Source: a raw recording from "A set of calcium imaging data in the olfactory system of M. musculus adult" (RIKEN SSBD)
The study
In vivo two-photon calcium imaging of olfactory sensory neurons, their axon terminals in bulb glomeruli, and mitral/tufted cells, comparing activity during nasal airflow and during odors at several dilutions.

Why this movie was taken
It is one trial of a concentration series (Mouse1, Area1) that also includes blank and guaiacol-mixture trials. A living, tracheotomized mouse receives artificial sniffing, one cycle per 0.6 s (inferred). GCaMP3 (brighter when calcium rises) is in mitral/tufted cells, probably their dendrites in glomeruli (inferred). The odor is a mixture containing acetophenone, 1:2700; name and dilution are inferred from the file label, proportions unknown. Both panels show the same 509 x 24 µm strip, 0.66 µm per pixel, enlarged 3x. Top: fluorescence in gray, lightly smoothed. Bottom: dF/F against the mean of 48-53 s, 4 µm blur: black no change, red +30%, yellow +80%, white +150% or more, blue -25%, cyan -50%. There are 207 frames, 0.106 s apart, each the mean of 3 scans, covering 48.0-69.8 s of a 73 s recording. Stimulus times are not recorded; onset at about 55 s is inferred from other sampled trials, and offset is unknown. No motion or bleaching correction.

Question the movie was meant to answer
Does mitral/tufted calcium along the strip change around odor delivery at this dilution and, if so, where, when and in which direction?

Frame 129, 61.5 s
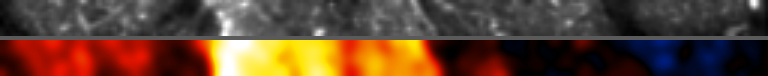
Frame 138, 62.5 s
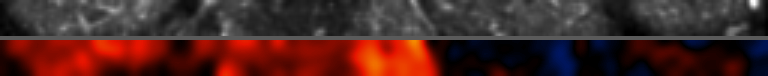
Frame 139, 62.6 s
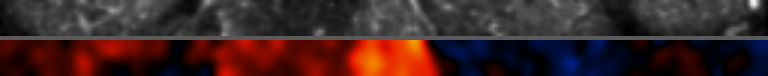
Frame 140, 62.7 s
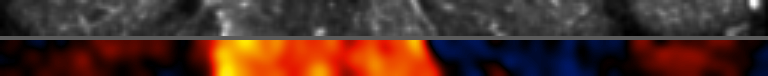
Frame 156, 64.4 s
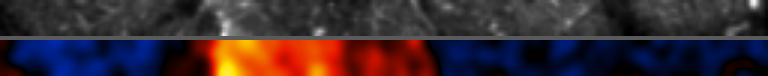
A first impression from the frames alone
Suppression of the right territory does not track the strong glomerulus: it lifts before that glomerulus collapses and does not return when it re-fires. Seen: the right core is 5-9% low through 61.5 s but already near baseline at 61.7 s, while the strong glomerulus is still brightly active. It crests at about +16% at 62.2 s. When the strong glomerulus is driven again from 62.7 s to crests of +90-100%, the right core still shows positive crests (about +13 to +16% at 62.8 and 63.4 s). Inference: lateral inhibition driven by the strong glomerulus's output alone should have returned. Suppression follows the odor or airflow period instead, so odor reducing the sensory neurons' own airflow response, or inhibition recruited by other glomeruli or by a higher activity threshold, fits better. GCaMP3 decay and the smaller late response (mean about +80%) keep a threshold effect possible.

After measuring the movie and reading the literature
Odor-dimmed glomerulus recovers while strong neighbor re-fires
In one odor trial in a mouse olfactory bulb, a glomerulus that dims and loses its airflow rhythm during a dilute odor brightens again when the odor ends and stays near baseline while a strong neighbor about 0.27 mm away resumes firing, though a second trial with another odor did not show this and the cause is untested.

The pixels confirm the observation, but its general form is not supported: the right glomerulus stays unsuppressed during strong re-firing of its neighbor in 1 of 2 trials where this could be seen.

In the 1:2700 acetophenone-mixture trial, the right core falls to -13% in late odor and its sniff ripple shrinks to 2.1%, below every pre-odor baseline window (4.8-9.9%). It steps up by 33.6 points at odor end, against a null maximum of 6.6. While the strong glomerulus re-fires to about +175%, the right core crests near +28% and then stays near baseline. Motion, clipping, scatter and display do not explain this.

'Lifts before the strong glomerulus collapses' adds little: both changes fall in one sniff. 'Does not return' carries the argument, yet whether the strong glomerulus is driven equally is mixed. Its rise per sniff is similar, but its sustained level and, at four of five assumed indicator decay times, its estimated early post-odor drive are lower after odor. A threshold or sustained-level effect therefore stays open, about 25%.

The other movies help unevenly. Suppression with loss of ripple repeats at 1:8100, deeper and with a weaker strong glomerulus. The step up at odor end occurs in 3 of 3 acetophenone-mix trials and not in the blank. At 1:100 it occurs while the strong glomerulus is already silent, so release from it did not cause that step; but there the right core was above baseline and kept its ripple, so it may be a different process. No single imaged glomerulus shuts off at odor end in all three trials.

The guaiacol trial goes against the claim. The right core sits near -40% while the strong glomerulus re-fires at about +235%. It had been strongly excited and was below baseline when the strong glomerulus was lowest, so after-suppression is an adequate but untested excuse.

I put about 60% on the cause following the acetophenone odor period and not the strong glomerulus alone. What is seen is bulb output in one area of one mouse, one trial per condition. Untested are whether the odor suppresses the sensory neurons' airflow response or other glomeruli supply inhibition, and what drives the re-firing (lingering odor or persistent activity).

The kind of result is known. Sparse, unorganized lateral inhibition (PMC6367436) and suppressed-to-excited glomeruli (PMC11908152) are in print. What is left is one within-trial example. The probable source paper could not be read and may show it. Sensory-terminal imaging with repeated trials, or focal silencing of the strong glomerulus, would decide.

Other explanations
1. S inhibits R with a threshold or through its sustained level (about 25%). For: post-odor cycle means of S never reach the odor-period range; decay-corrected drive after odor is lower than in odor at four of five assumed decay times, and at 62.7-63.9 s is also below the 1:8100 odor drive at three of five; guaiacol shows low R with high S. Against: similar per-sniff increments; 1:8100 suppresses R more (-20.7% against -13.1%) with weaker S (+223% against +258%). The positive R-S correlations within odor (r = +0.95, +0.62) are slow trends in single trials and carry little weight.

2. Rebound or odor-off excitation masks continuing inhibition from S (about 10%). For: R is above baseline for 2-3 sniffs after every acetophenone-mix trial. Against: R then sits near 0 with ripple 5.7% for seconds while S is about +175%.

3. Inhibition from mid or R1 (inside the second sub-hypothesis). For: mid falls at odor end at 1:2700 and 1:8100; R1 falls from +126 to -3% at 1:100. Against one common source: mid is silent at 1:100 and R1 at 1:8100.

4. Valve or flow switch: could time the small first lift at 61.7 s, as L bursts at both switches in the blank; but R shows no step in the blank.

5. Guaiacol trial: R had been excited to +90% and was already -19% in the cycle where S was lowest (+86%), later flat with ripple about 1%. Post-excitatory suppression or lingering ligand would explain it, but this is untested.

6. Motion, clipping, scatter or display (about 5% with anything unlisted): see checks.

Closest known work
Nearest opened: PMC6367436 (passages). Optogenetic stimulation of glomeruli shows strong lateral inhibition of mitral/tufted cells from only about 5% of surrounding glomeruli, randomly spread. Same: an active glomerulus usually need not inhibit a given neighbor. Differs: spikes and light, no odor-end comparison. Left as new: one within-trial example of a suppressed glomerulus recovering while an identified strong one re-fires.

PMC11908152 (passages): mitral/tufted glomeruli include suppressed-to-excited concentration curves, with more excitation driving more suppression in subsets. Same: R is suppressed at 1:8100 and 1:2700 and excited at 1:100. Differs: passages read do not address odor end. It also supports the network-inhibition reading.

PMC6597857 (passages): artificial inhalation; suppression linked to odor or clean-air inhalation is rare at 0.25 Hz and, citing Economo 2016, more common at 2 Hz; small after-odor transients are ascribed to incomplete clearance. Differs: no suppressed-versus-strong-neighbor comparison.

PMC7335155 (passages): antagonism in sensory neurons; inhibitory responses more easily detected in glomeruli. Differs: sensory input, freely breathing.

PMC13116878 (passages): basal glomerular map partly airflow-driven, permitting graded decreases to odor. Differs: basal activity.

Not opened: Iwata 2017, Inagaki 2020, Xu 2020 (PMC7443284, not available), Economo 2016.

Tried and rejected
Motion or focus drift: not the cause. Clipping: at most 0.13% of R pixels at either limit in any trial. Black level and gamma: change the size, not the sign; the color panel agrees. Scatter from S: the gap is positive in odor, opposite to R. Averaging of 3 scans gives about 5.7 frames per 0.6 s sniff, so it limits timing to about 0.1 s but cannot make a lasting step or remove ripple in one region only. Excerpting: the end of the recording (after 69.8 s) and the time before 48 s are not seen. Baseline drift: R drifts to -7% in late baseline of blank and guaiacol and to -13.5% in the 1:8100 tail, so late levels are less secure than the step. Withdrawn: 'lifts before collapse' as independent evidence, and the earlier statement that matched per-sniff increments show matched drive, since the decay-corrected estimate mostly says lower. A 1:900 movie is not in the list. No searches left.

